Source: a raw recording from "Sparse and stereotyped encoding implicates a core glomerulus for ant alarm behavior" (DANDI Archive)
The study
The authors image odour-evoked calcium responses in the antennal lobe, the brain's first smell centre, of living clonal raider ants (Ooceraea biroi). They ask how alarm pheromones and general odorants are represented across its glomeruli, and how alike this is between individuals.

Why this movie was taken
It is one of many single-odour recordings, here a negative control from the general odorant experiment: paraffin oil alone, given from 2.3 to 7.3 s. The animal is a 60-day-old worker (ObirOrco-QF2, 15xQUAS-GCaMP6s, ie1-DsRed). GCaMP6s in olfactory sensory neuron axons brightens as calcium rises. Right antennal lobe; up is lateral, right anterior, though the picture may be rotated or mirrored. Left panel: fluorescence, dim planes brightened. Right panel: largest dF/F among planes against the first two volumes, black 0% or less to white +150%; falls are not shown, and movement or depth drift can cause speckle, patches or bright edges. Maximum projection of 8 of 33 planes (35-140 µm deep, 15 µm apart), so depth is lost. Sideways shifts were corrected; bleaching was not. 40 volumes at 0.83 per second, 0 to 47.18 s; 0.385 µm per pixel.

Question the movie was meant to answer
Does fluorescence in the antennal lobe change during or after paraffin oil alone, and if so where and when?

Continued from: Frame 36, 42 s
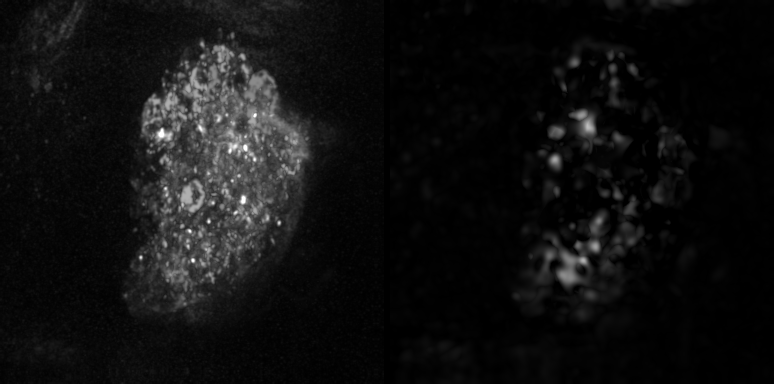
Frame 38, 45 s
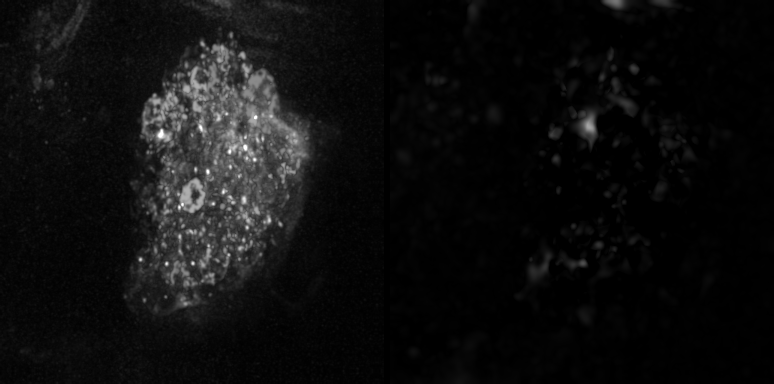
The lobe lingers in its displaced position, then swings most of the way back toward baseline depth by 45 s, nearly 38 s after the paraffin oil pulse. At 44 s the medial patch has spread into a mottled band spilling past the lobe's edge while a posterior dF/F spot stays bright. One volume later both have mostly faded, the central ring-shaped glomerulus has its thick rim back, and lateral glomeruli are outlined again. Loss that fast again favours displacement over strong, widespread firing.

The compact spot at the arch's posterior foot does not follow. It has stayed near twice its starting fluorescence since 39 s, through two returns, outlasting the bright spots beside it, so local spontaneous calcium entry is more plausible. Yet it tapers into a point instead of filling a glomerulus, and fibres outside the lateral edge have sharpened, so the tissue is probably still offset and slow drift remains an alternative. Its late appearance gives no link to the solvent.

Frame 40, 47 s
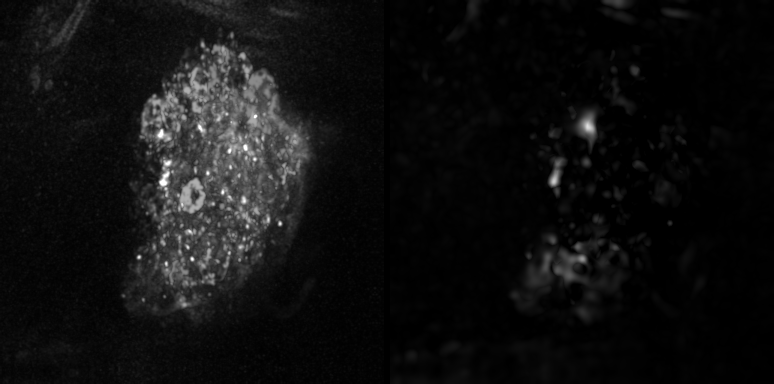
The whole lobe probably swings past its baseline depth at 46 s, opposite to the earlier wide displacements and toward the position it held at 1 s, then comes back by 47 s, about 40 s after the paraffin oil pulse. The dF/F panel shows this weakly because that position is part of its baseline. Medial dF/F streaks at 46 s become the familiar mottled patch with dark cores by 47 s, while the central ring-shaped glomerulus keeps its thick rim.

Beside that ring, a chain of axon puncta brightens over the same two volumes. It is not the posterior cluster of the earlier displacements but lies nearer the ring, where a chain was bright from 1 to 5 s. Movement may have brought it back, yet it gains further as the lobe returns, so local calcium entry is also possible.

The compact spot at the arch's posterior foot shrinks and dims at 46 s, then regains its tapered form. The swing explains the dip without explaining why the spot has glowed since 39 s, so local firing remains plausible but unproven.

Across the recording, the sensory axons show no clear glomerulus-filling rise timed to the solvent. Most fluorescence changes recur with apparent brain movement, which could still mask small responses.

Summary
In the ant's antennal lobe, Orco-expressing sensory axons sort by receptor into glomeruli; odour-driven spikes let calcium into their terminals, and GCaMP6s brightens. The lobe is already moving between 0 and 1 s, before paraffin oil, and probably shifts in depth again at 2.4, 4 and 6 s, with no clear glomerulus-filling rise. Another displacement follows at 8 s, then a return at 10-11 s. Wide displacements recur around 12-13, 17-18, 25, 31-33, 39 and 42-44 s, without further solvent; at 46 s the lobe swings the opposite way, toward its 1 s position. Most displacements redraw glomerular outlines and scatter dF/F gains lobe-wide, and most gains vanish within about one volume as the lobe returns. Strongly loaded terminals should fade more slowly, so tissue movement, probably from muscle or haemolymph pressure, explains most changes. The medial end often shifts separately. One compact spot stays raised from 39 s, and by 47 s a medial patch and a chain of puncta beside the central ring are raised too.

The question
The movie answers this partly. Fluorescence does change during and after paraffin oil, but I see no clear, glomerulus-filling calcium response timed to it. Mean lobe fluorescence never rises: it is about 6% below its start by the end of the pulse and about 10% below late on. In the same animal's 3-hexanone recording it climbed by about 75%, and single glomeruli rose three- to fourfold and stayed high for more than 10 s. Increases during the pulse (2-7 s) come with altered outlines, and the lateral band, anterior arch and medial spots recur later without solvent. At 10-11 s the lobe is near its baseline depth and mostly dark in dF/F apart from a fading medial band, which argues against a strong, lasting response. A weak or brief response could be hidden by movement, decreases are not displayed in dF/F, and the baseline itself mixes two positions. Earlier work on this ant also excluded some trials for motion artefacts (PMC11265976). One animal and one trial cannot show that paraffin oil is inert.

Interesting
1. The brain moves repeatedly and its medial end shifts partly on its own (28-29, 35-38 s). Pharyngeal or gut muscle, or haemolymph pulses, may push an unevenly anchored lobe. I am fairly confident of movement, not of its source. Movement precedes stimulus onset, so the solvent need not trigger it. Test: faster imaging with a calcium-insensitive marker, muscle recording, and blank or sham deliveries.

2. The central glomerulus keeps a bright rim and dark core whenever the lobe is near baseline (0, 10, 34, 47 s). Its sensory terminals may be confined to the rim, leaving the core to other neurites. The shape is clear, the explanation moderately likely. Test: synaptic staining with projection neuron and interneuron fills.

3. A compact spot, about 5 µm across, at the anterolateral arch's posterior foot brightens modestly from 35 s and nearly doubles from 39 s, dipping only with the 46 s swing. Its neighbours resemble earlier volumes in which it was dark, so spontaneous local calcium entry is plausible; slow drift is the main alternative, and confidence is moderate to low. The chain beside the central ring, bright from 1 s and again at 46-47 s, is a weaker candidate. Neither is timed to the solvent. Test: longer, motion-corrected stimulus-free recordings, before and after silencing the antenna.

